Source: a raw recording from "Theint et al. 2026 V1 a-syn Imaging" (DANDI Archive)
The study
Lewy body dementias involve alpha-synuclein aggregates in cortical neurons and impaired visual perception. The authors inject primary visual cortex (V1) of Thy1-jRGECO1a mice with alpha-synuclein pre-formed fibrils, which seed aggregates, or a control solution, and image the awake mice through a cranial window over the following months.

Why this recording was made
It is one of many sessions, with gratings or a black screen, for comparing activity between treatments and over time; nobody chose it for what it shows. This is 6 months after injection; the file does not say which injection. Upper-layer V1 of a head-fixed mouse is filmed by two-photon microscopy. jRGECO1a brightens when neurons and their processes fire; it does not report aggregates. Left: fluorescence, fixed contrast. Right: dF/F against each pixel's 30th percentile, 0 to +61%; faint flickering grain is photon noise. Gratings in one of 8 directions were shown to the opposite eye for 1 s, with 3 s of gray between; onsets and directions are unknown. 150 frames, 0.4 s apart (four 10 Hz frames averaged), 0 to 59.6 s. Pixels 1.1 µm. Frames were rigidly aligned (largest shift 16 raw px), so edges may be affected; motion in depth and bleaching are uncorrected.

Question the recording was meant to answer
Which cells or processes in this field change in fluorescence while gratings are shown, when, and how strongly?

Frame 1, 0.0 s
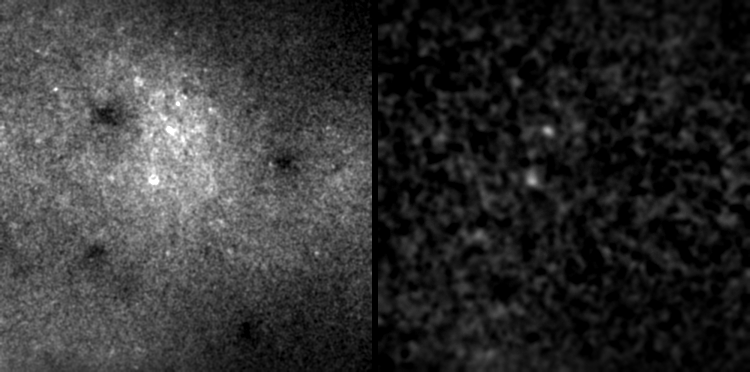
The upper layers of this mouse's V1 are a felt of dendrites and axons with some cell bodies among them, and in this Thy1 line mainly excitatory pyramidal neurons carry jRGECO1a. When such a neuron spikes, calcium enters through voltage-gated channels, binds the sensor and brightens it; the signal then fades as calcium is pumped out, with a half-decay of only about 110 to 180 ms in V1 of Thy1-jRGECO1a lines (PMC6181368). Each 0.4 s frame therefore blends many spikes, and a short burst may show in one frame only. V1 neurons typically prefer certain edge orientations or directions, so each grating should drive only a subset, while running and arousal can change activity without any stimulus. The recording probes which elements respond and how strongly, six months after an injection that could be fibrils or control.

Here most of the label is diffuse neuropil, with a few compact bright structures, one ring-like as expected of a soma with a sensor-poor nucleus. The dark gaps are probably vessels crossing the plane, since plasma carries no sensor.

The network is mostly quiet: dF/F is near baseline except in two compact structures, the ring-like one and a neighbour, both modestly raised. They are probably small somata or thick dendrites cut across, firing or still clearing calcium. Whether a grating drove them cannot be told.

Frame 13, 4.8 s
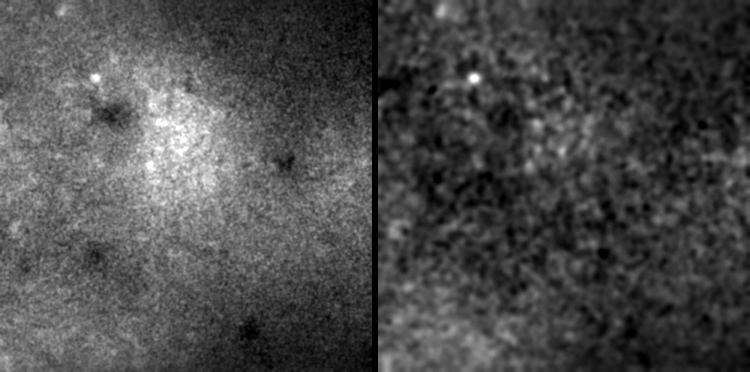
Activity here is sparse and passes from one soma-sized element, about 10 µm across, to another. The two structures raised at the start are near baseline by 0.8 s. An element beside the right-hand vessel then peaks at 1.2 s, near +58% dF/F, and fades over the next second or so. One at the left margin is bright from 3.2 to 4.0 s and mostly faded at 4.8 s; another, above the upper-left vessel, climbs from faint at 3.2 s to its peak at 3.6 s and stays bright through 4.8 s. A sensor this fast would not hold a signal for a second after one burst, so the longer rises suggest repeated firing.

The neuropil dips at 2.0 s, then brightens almost everywhere by 4.8 s, most of all in the lower left. The vessel gaps hold their positions and the fine texture weakens only slightly, so shared drive to many fine processes, from a grating or from arousal, is likelier than a large change of depth.

The starting ring faded from the raw fluorescence too, as a dimly labelled soma would once it stopped firing, though a small depth shift cannot be excluded. Without onset times, none of this can be assigned to a grating.

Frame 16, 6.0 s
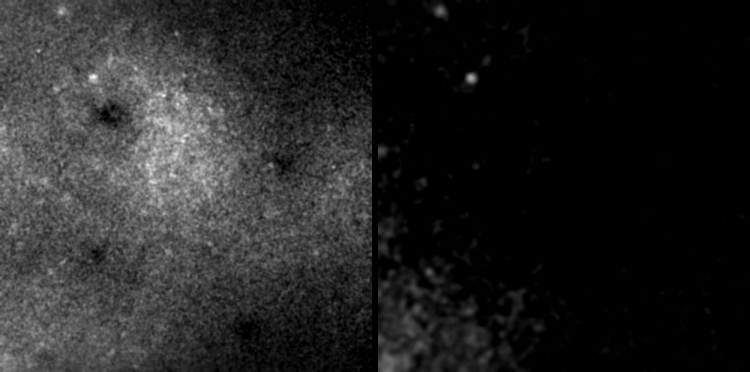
The field's shared brightness peaks and then collapses, while a few individual elements outlast it. The neuropil is raised everywhere at 5.2 s, weaker at 5.6 s, and by 6.0 s only about a tenth of the field, mainly the lower left, is still clearly above baseline. The vessel gaps stay in place and the pattern of puncta is much the same across the fall, so the plane probably held. A shared pause in firing fits, since this sensor halves within about 0.2 s; light loss or blood absorption could add. The lower left lags the rest by about a tenth of its brightness, so input may be regional or the tissue may tilt slightly there.

The element above the upper-left vessel stays bright through 5.2 s, then fades but remains clearly raised at 6.0 s. Another at the top margin strengthens by 5.2 s, holds at 5.6 s, and then weakens. These separate time courses against a falling neuropil suggest local firing followed by calcium clearance. A left-margin element brightens only at 5.2 s, which a short burst could produce.

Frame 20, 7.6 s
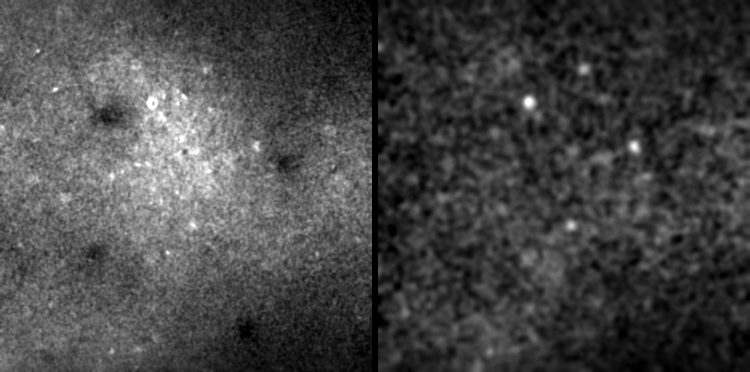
The field passes through a trough and then brightens almost everywhere, most simply as renewed shared input to the neuropil. The element above the upper-left vessel, which outlasted the neuropil, is barely above baseline at 6.4 s, as calcium clearance would produce. By 6.8 s nothing exceeds baseline and the dimming is nearly uniform. The neuropil recovers faintly at 7.2 s and strongly at 7.6 s. The vessel gaps do not move, and the fine texture before and after matches about as well as the dim, noisier frames allow, so this need not be tissue returning to focus.

At 7.6 s a ring-like profile, probably a soma with a sensor-poor nucleus, stands out beside the upper-left vessel at about +42% dF/F. The element near the right-hand vessel, which was bright at 1.2 s, is bright again at nearly the same strength, about +58%, and two weaker ones rise too. Their reappearance at fixed places against stable vessels makes firing the better reading, although a small depth shift could still add.

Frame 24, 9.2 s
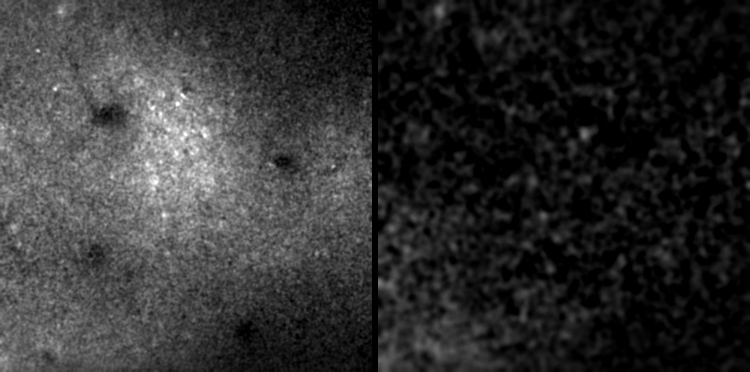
The compact elements and the neuropil part ways here, as expected if brief somatic bursts ride on a longer shared input. The ring and the three other elements bright at 7.6 s are faint or near baseline by 8.0 s, while the neuropil stays raised, especially in the lower half and to the right. With a half-decay of about 110 to 180 ms (PMC6181368), a single 0.4 s step can empty a burst, so their joint loss does not require leaving the focal plane, and the fine texture matches closely between these two frames.

At 8.4 s the element above the upper-left vessel is bright for a single frame, which a short burst could produce. A left-margin element brightens with it but stays raised at 8.8 s, suggesting firing that lasted longer. The ring-like soma in the central patch, seen at the start, becomes visible again at 8.8 s.

By 9.2 s the neuropil has fallen to only slightly above baseline, about half the field still being raised. This is a mild decline, not another collapse like that at 6.8 s, and the lower left is again the last to dim.

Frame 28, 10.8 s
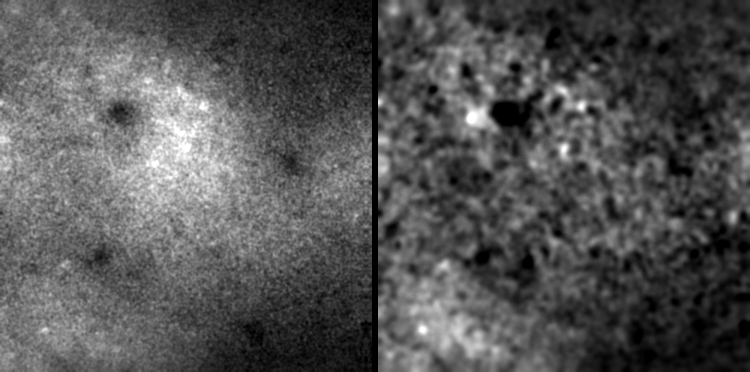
The network stays mostly quiet until 10.4 s; then the tissue lurches, and most of the brightening at 10.8 s cannot be read as firing. In the quiet stretch, a compact element above the upper-left vessel brightens at 9.6 s, weakens at 10.0 s and is faint by 10.4 s. With the surrounding neuropil near baseline and the vessel gap steady, a short burst followed by calcium clearance is plausible, although the central puncta are already blurring by 10.4 s, suggesting drift in depth.

At 10.8 s all four vessel gaps have jumped the same way by about 4 to 8 µm, most at the upper-left vessel, leaving a strong apparent rise where that vessel had been and an apparent loss where it now lies. The fine texture of puncta is also largely replaced, so the plane changed depth as well as sliding, perhaps as the mouse moved. The broad lower-left neuropil rise began faintly at 10.4 s, so it may include real activity, possibly arousal-related, but depth change could also produce it.

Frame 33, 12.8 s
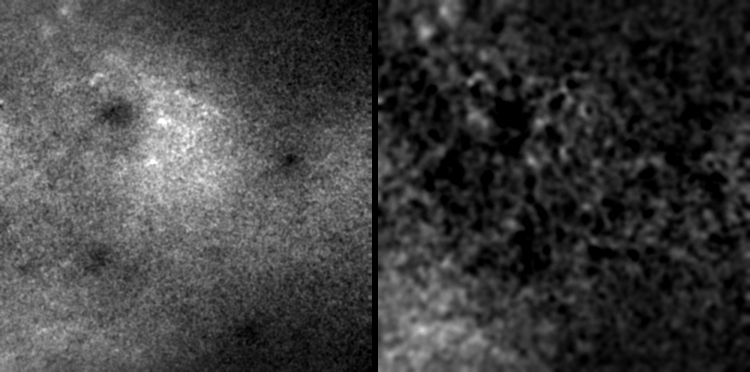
The neuropil's broad rise builds to 11.6 s, holds partly through 12.0 s, then eases, but the field is still modestly raised at 12.8 s. A shared drive from a grating or from arousal could contribute. However, the rise comes while the tissue is displaced: the vessel gaps stay shifted by about 4 to 9 µm to 12.0 s and the puncta that normally fill the plane are missing. At 12.4 s the gaps move most of the way back and central puncta sharpen, and by 12.8 s some have slid out again by a few micrometres, so movement probably explains much of the rise and its decline.

The lower-left neuropil stays more than a tenth brighter, relative to the rest, throughout the displacement, which favours a different depth over a local response.

A punctum beside the upper-left vessel peaks in dF/F at 12.4 s but remains visible in raw fluorescence at 12.8 s, so refocusing could suffice. Two compact elements near the upper-left margin brighten at 12.8 s while the neuropil falls, making them better firing candidates, though they may have entered the plane.

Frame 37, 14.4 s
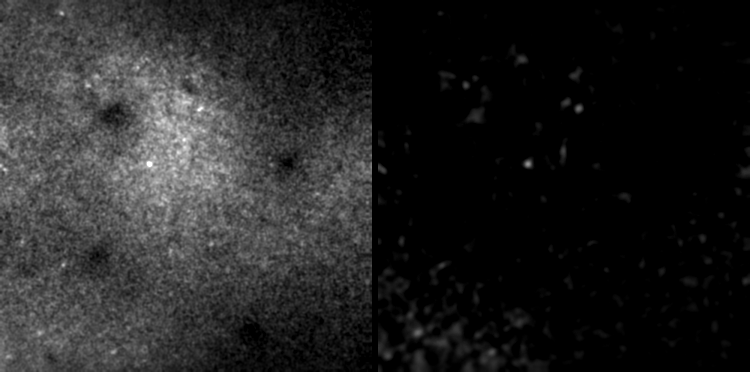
The tissue finishes its movement and the neuropil falls into a deep trough. The neuropil rises modestly by 13.2 s. At 13.6 s the vessel gaps slide out by several micrometres once more, and sharp puncta appear together in the centre, at the left margin and in the lower left, probably fine processes cut across; so many sharpening at once points to a depth change. By 14.4 s nearly the whole field is at or below baseline, almost as low as at 6.8 s, with even the lower left only faintly raised. The fall from 13.6 s is partly tissue returning. But the low itself is seen with the gaps back in place and much of the usual texture restored, so the neuropil is probably quiet here as it was at 6.8 s.

The two elements near the upper-left margin shrink from soft patches into points by 13.6 s, then fade, so they were probably fine processes coming into focus, weakening my earlier firing reading. A lower-left punctum stays bright at 14.0 s as its surroundings dim, then fades; a central one persists at 14.4 s. Either could be active, but selective focus explains them equally well.

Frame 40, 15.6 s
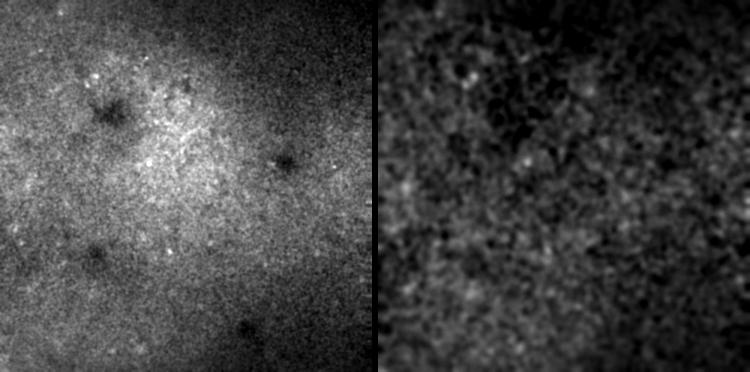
The neuropil stays at its low for about a second, then brightens across most of the field within one frame, probably through synchronous input to many fine processes. At 14.8 s even the lower-left neuropil, which outlasted the earlier declines, is near baseline; this deepest point comes 8.0 s after the trough at 6.8 s, or two grating cycles. A faint recovery starts in the lower half at 15.2 s, and by 15.6 s the rise is widespread but modest. The vessel gaps hold still and the fine texture is the same before and after, so a large change of depth is unlikely. Points do appear above the upper-left vessel and a thin process shows in the centre, so small focus changes may add. A grating or arousal could supply the input.

A central punctum stays visible through both the trough and the rise, with its dF/F weakening to 15.2 s. It may be a process clearing calcium, or simply one that stays in focus. No compact element rises strongly enough above the shared brightening to be called a distinct responder.

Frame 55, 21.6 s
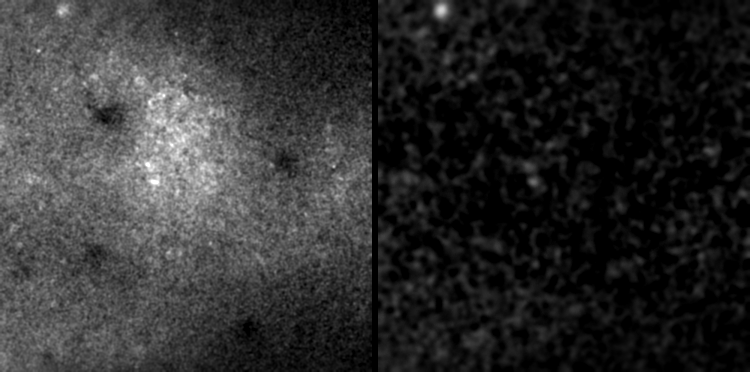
A soma in the central patch, at the place where the ring-like profile stood at 0.0 s, gives the best evidence of firing so far. It is bright at 16.8 and 17.2 s, weaker at 17.6 s and gone by 18.0 s, then bright again at 20.8 and 21.2 s and fading at 21.6 s, reaching about +35% dF/F each time. At 16.8 s a neighbouring spot and elements above the upper-left vessel, at the left margin and below the centre brighten too. At 20.8 s it stands out alone: the neuropil is only modestly raised and the vessel gaps do not move. The two peaks are 4.0 s apart, matching the grating cycle, and each lasts about as long as the 1 s grating, but two events with unknown onsets cannot establish a visual response.

The neuropil drops at 18.0 s and again at 21.6 s, soon after the soma's peaks in both cases, and the fine texture stays steady throughout. These drops therefore probably reflect the neuropil's own activity more than depth motion. A top-margin element brightens at 21.2 to 21.6 s against the second drop and is a fair firing candidate.

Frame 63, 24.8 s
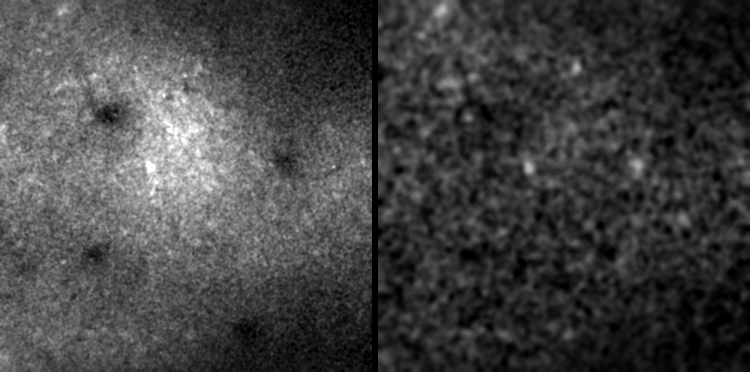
The neuropil goes through another collapse and recovery, with a few compact elements rising out of step. At 22.0 s most neuropil falls below baseline and at 22.4 s only about a twentieth of the field is clearly raised, 4.4 s after the last low point. A soma-sized element between the upper-left vessel and the central patch is bright at 22.0 s and gone by 22.8 s, which a brief burst could produce with so fast a sensor. The neuropil then recovers widely by 23.2 s and remains modestly raised. The texture of the plane is much the same before and during the low, so shared synaptic input rising and falling explains this better than refocusing.

At 24.8 s a spot beside the central soma brightens, separate from it by about 15 µm, so it is a neighbouring cell or a thick process; the soma itself is still near baseline. Others near the right-hand vessel and above the central patch rise a little too. The top-margin element fades by 22.8 s and partly returns by 24.8 s, about 4 s after its last rise began to build, which fits renewed firing.

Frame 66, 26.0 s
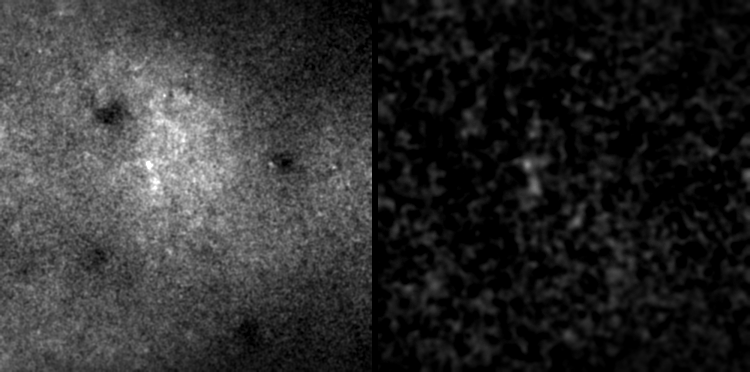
The central soma fires again beside its already bright neighbour, and both survive a fresh decline of the neuropil, so local calcium entry is a good explanation. The soma joins the neighbour end to end at 25.2 s, reaching about +36% dF/F, and both remain bright at 25.6 s with a fainter spot beyond. The spots are roughly 15 to 25 µm apart and too broad for boutons; they could be a row of neighbouring cells or one thick, obliquely cut dendrite. Meanwhile the shared brightness does not rise, and the element near the right-hand vessel is gone by 25.2 s, which argues against general refocusing.

This third peak of the soma comes 4.4 s after that at 20.8 s, close to a grating cycle given 0.4 s frames. By 26.0 s more than half of the field is at or below baseline, again soon after the soma's peak, while the texture of the plane is unchanged. The pair stays modestly raised, as expected of calcium being cleared. The top-margin element holds to 25.2 s, then fades before this drop.

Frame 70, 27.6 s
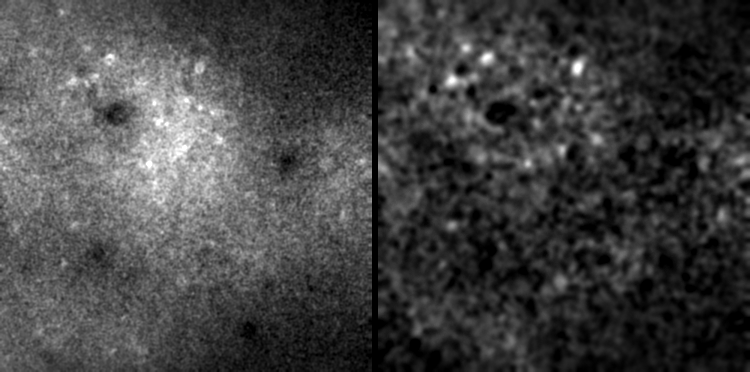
Activity in the upper layers shifts away from the central pair, and the tissue probably moves slightly as well. The pair is near baseline by 26.4 s as the neuropil partly recovers; one spot of it rises again at 26.8 s, then weakens, so the clearance is not a simple decay.

The strongest signal, a filled round profile beside the upper-left vessel, appears at 27.2 s, near +48% dF/F, and is much weaker at 27.6 s. It lies where the ring-like soma stood at 7.6 s, so this is probably the same cell. A sensor that halves in under 0.2 s can lose most of a burst within one frame, so firing explains the brief flash well, though a filled instead of ring-like outline suggests the plane cuts it at a different depth.

An element above the central patch is raised from 26.4 s and is strongest at 27.6 s, when raw fluorescence shows a small ring, possibly a soma. Two elements above the vessel brighten then too, the vessel gap falls well below baseline and the usual texture weakens, so a change of depth probably contributes here.

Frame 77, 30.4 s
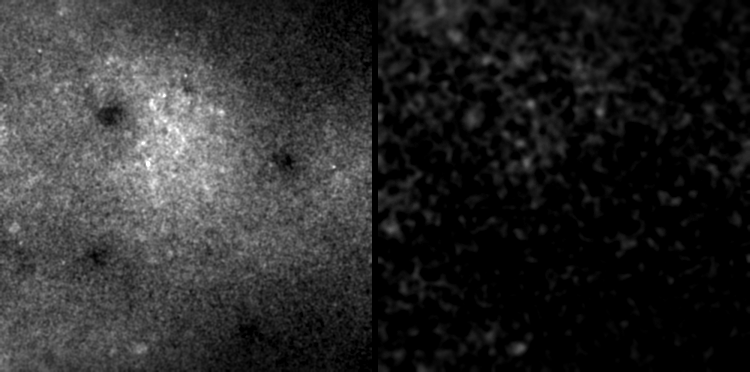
The central soma fires once more, in turn with its neighbours. It and the adjoining spot are strong at 28.8 s, about +37% dF/F, and a third spot joins them further along by 29.6 s. At 30.0 s the soma has dropped out while its neighbours persist, and another lights up beyond. If these were one process, calcium should dim along it together; separate cells or processes with their own firing times explain the staggered changes better, because the neuropil texture and vessel gaps are steady from 28.8 to 30.0 s. A changing depth or tilt remains a weaker alternative.

This peak follows those at 16.8, 20.8 and 25.2 s by roughly one grating cycle each, so a repeated visual drive is becoming the likeliest cause. Most neuropil falls below baseline by 30.4 s, as it also did soon after the earlier peaks, so the soma and the neuropil seem to share one rhythm.

The three elements near the upper-left vessel and the small ring above the central patch all fade by 28.0 s, as the usual texture returns, which weakens my reading of that ring as firing.

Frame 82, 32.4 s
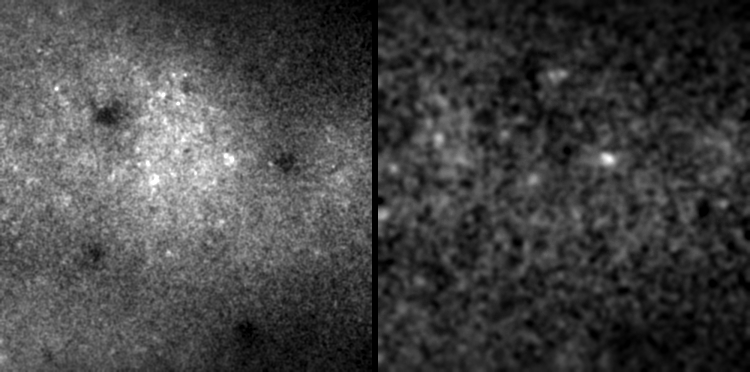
The upper layers sink into another trough, then brighten widely, and one compact element rises well above that shared recovery. The central group is nearly gone by 30.8 s, when two elements flash near the upper-left margin and below the upper-left vessel. Both vanish by 31.2 s, as a short burst seen through this fast sensor could, though they may only have crossed the plane. By 31.6 s almost all neuropil is at or below baseline.

The neuropil recovers at 32.0 s and covers most of the field by 32.4 s, as expected of shared input. The texture of the plane matches well before and after, so refocusing is at most a small part of it. A small ring in the central patch becomes visible at 32.4 s, where the repeatedly firing soma lies, and is beginning to rise.

An element between the central patch and the right-hand vessel, about 13 µm across and probably a soma, is distinct at 32.0 s and brighter at 32.4 s. That growth makes it a reasonable firing candidate, but its outline changes from oblong to rounder, so the plane may be cutting it differently.

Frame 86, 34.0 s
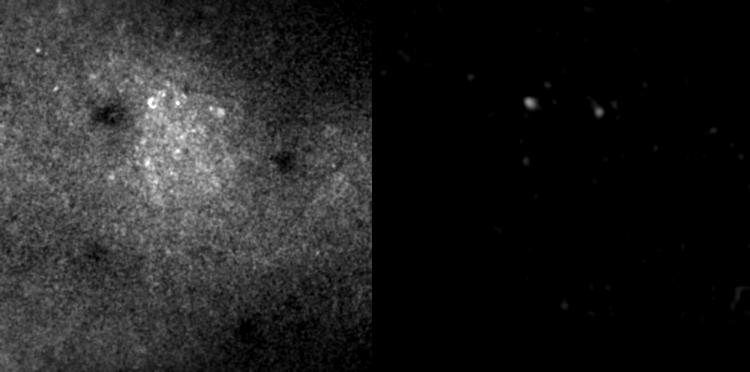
The neuropil's shared brightness ebbs in two stages and ends in one of the deepest troughs so far, while signals hop between compact elements. The element near the right-hand vessel is almost gone by 32.8 s. The central soma fires instead at 32.8 and 33.2 s, about +35% dF/F, again 4 s after its last peak. By 33.6 s adjoining spots have taken over as it fades, suggesting neighbours that fire slightly later.

By 34.0 s almost the whole field, including the usually persistent lower left, is at or below baseline, nearly as low as at 6.8 s. The texture of the plane is unchanged across the fall, so tissue leaving focus does not explain it. A shared end of input, followed by clearance on this sensor's fast time scale, fits; lost light or blood absorption could add to so uniform a drop. It comes within about a second of the soma's peak, as the earlier drops did. An element above and to the right of the central patch, bright from 33.6 s, stays raised despite the trough, making it a fair firing candidate. A crisp ring beside the upper-left vessel, probably the soma seen there at 7.6 and 27.2 s, stands out at 34.0 s and may be firing too.

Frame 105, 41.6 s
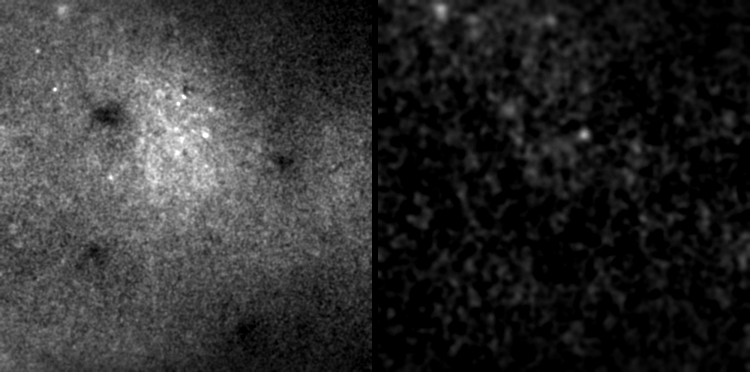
The upper layers climb out of their trough, then swing repeatedly between modest rises and deep lows, with strong signals confined to a few compact elements. By 35.2 s the neuropil is moderately raised and the ring has faded; the element to its right, bright in the trough, holds through 34.8 s, as ongoing or repeated firing would. The neuropil is low at 36.0 and 38.0 s and lowest at 39.6 to 40.0 s, when almost nothing exceeds baseline, then recovers by 40.8 s.

The central soma rises again between 36.8 and 37.6 s, more weakly, one cycle after its last peak. Two elements flanking the right-hand vessel are bright at 37.6 s. Elements beside the upper-left vessel and at the left brighten at 40.8 s and are still visible at 41.2 s, and one at the central patch's right edge, plus a soft top-margin element, at 41.6 s. Their separate timing against steady vessel gaps makes local firing plausible.

At 40.4 s the left-hand neuropil is raised while much of the right is below baseline; tilt could cause this, as could local input. Two sharp upper-left points persist throughout without a clear dF/F rise, so brightness alone does not mark activity.

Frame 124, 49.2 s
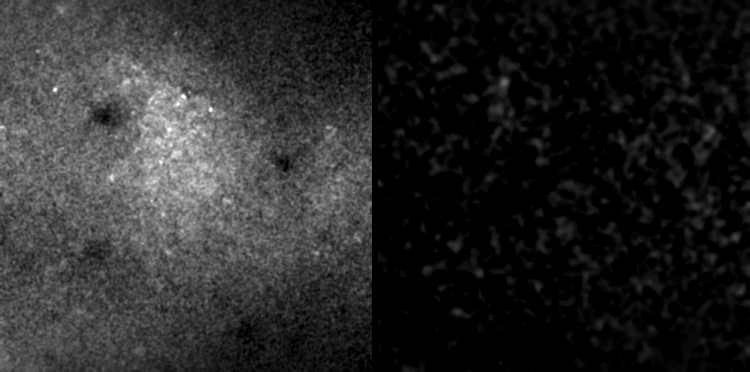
The neuropil swings through three deep troughs with rises between them, and the strongest event belongs to one soma. Almost nothing exceeds baseline at 42.4 s, apart from an elongated element in the lower left at 42.0 to 42.4 s. The field is low again at 46.0 s, rises broadly by 47.2 s, and is emptiest at 48.4 s. Vessel gaps hold their place and the texture is much the same at the 47.2 s peak and the 48.4 s low, so shared input rising and stopping explains these swings better than depth. The lows at 42.4 and 46.0 s are close to a grating cycle apart, but that at 48.4 s is not, so other drive such as arousal must contribute.

The element beside the right-hand vessel, a ring-like soma about 11 µm wide, builds from 44.4 s and peaks at 45.2 s near +70% dF/F. It then fades in steps through the trough, faint by 46.8 s, and brightens again at 47.6 s. That decline while the neuropil is already low makes it a strong firing candidate. The central soma brightens only modestly, at 43.2 to 43.6 s. A left-margin element is bright at 46.0 to 46.4 s and still visible at 46.8 s.

By 49.2 s the lower left falls mostly below baseline while the right stays faintly raised, so the lower left does not always dim last.

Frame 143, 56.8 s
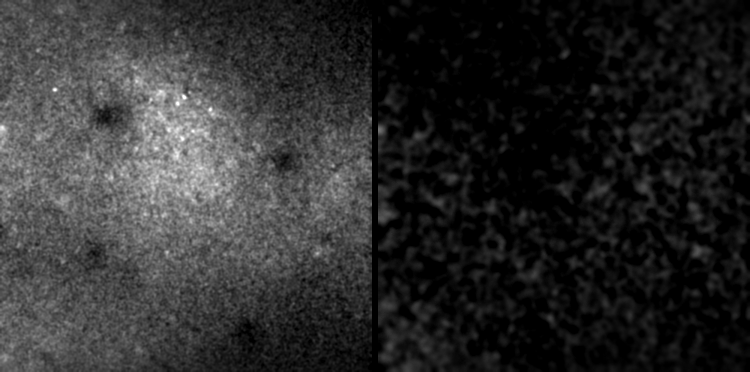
The upper layers stay low for several seconds, with brief partial rises, then brighten broadly. Most neuropil is near or below baseline from 50.4 to 52.8 s, emptiest at 50.8 s, although slow dimming of the whole clip lowers dF/F here. Little stands out beyond two elements right of the upper-left vessel at 49.6 s, a right-margin element at 50.4 s and two puncta at 52.8 s. The neuropil rises across most of the field for one frame at 53.2 s, with the central soma brightening weakly at 53.2 to 53.6 s, and is low again by 54.0 s.

At 54.4 s two compact elements near those puncta become strong in both raw fluorescence and dF/F. The neuropil builds to a peak at 55.2 s, when a soma-sized element at the upper edge of the central patch reaches about +57% dF/F and stays bright at 55.6 s. With the vessel gaps steady, these are fair firing candidates.

At 55.6 s the neuropil is still raised on the left and below while the upper right has dropped below baseline. Tilting tissue or regional input could explain this uneven pattern. By 56.0 s most of the rise has gone, and it is only partly back by 56.8 s.

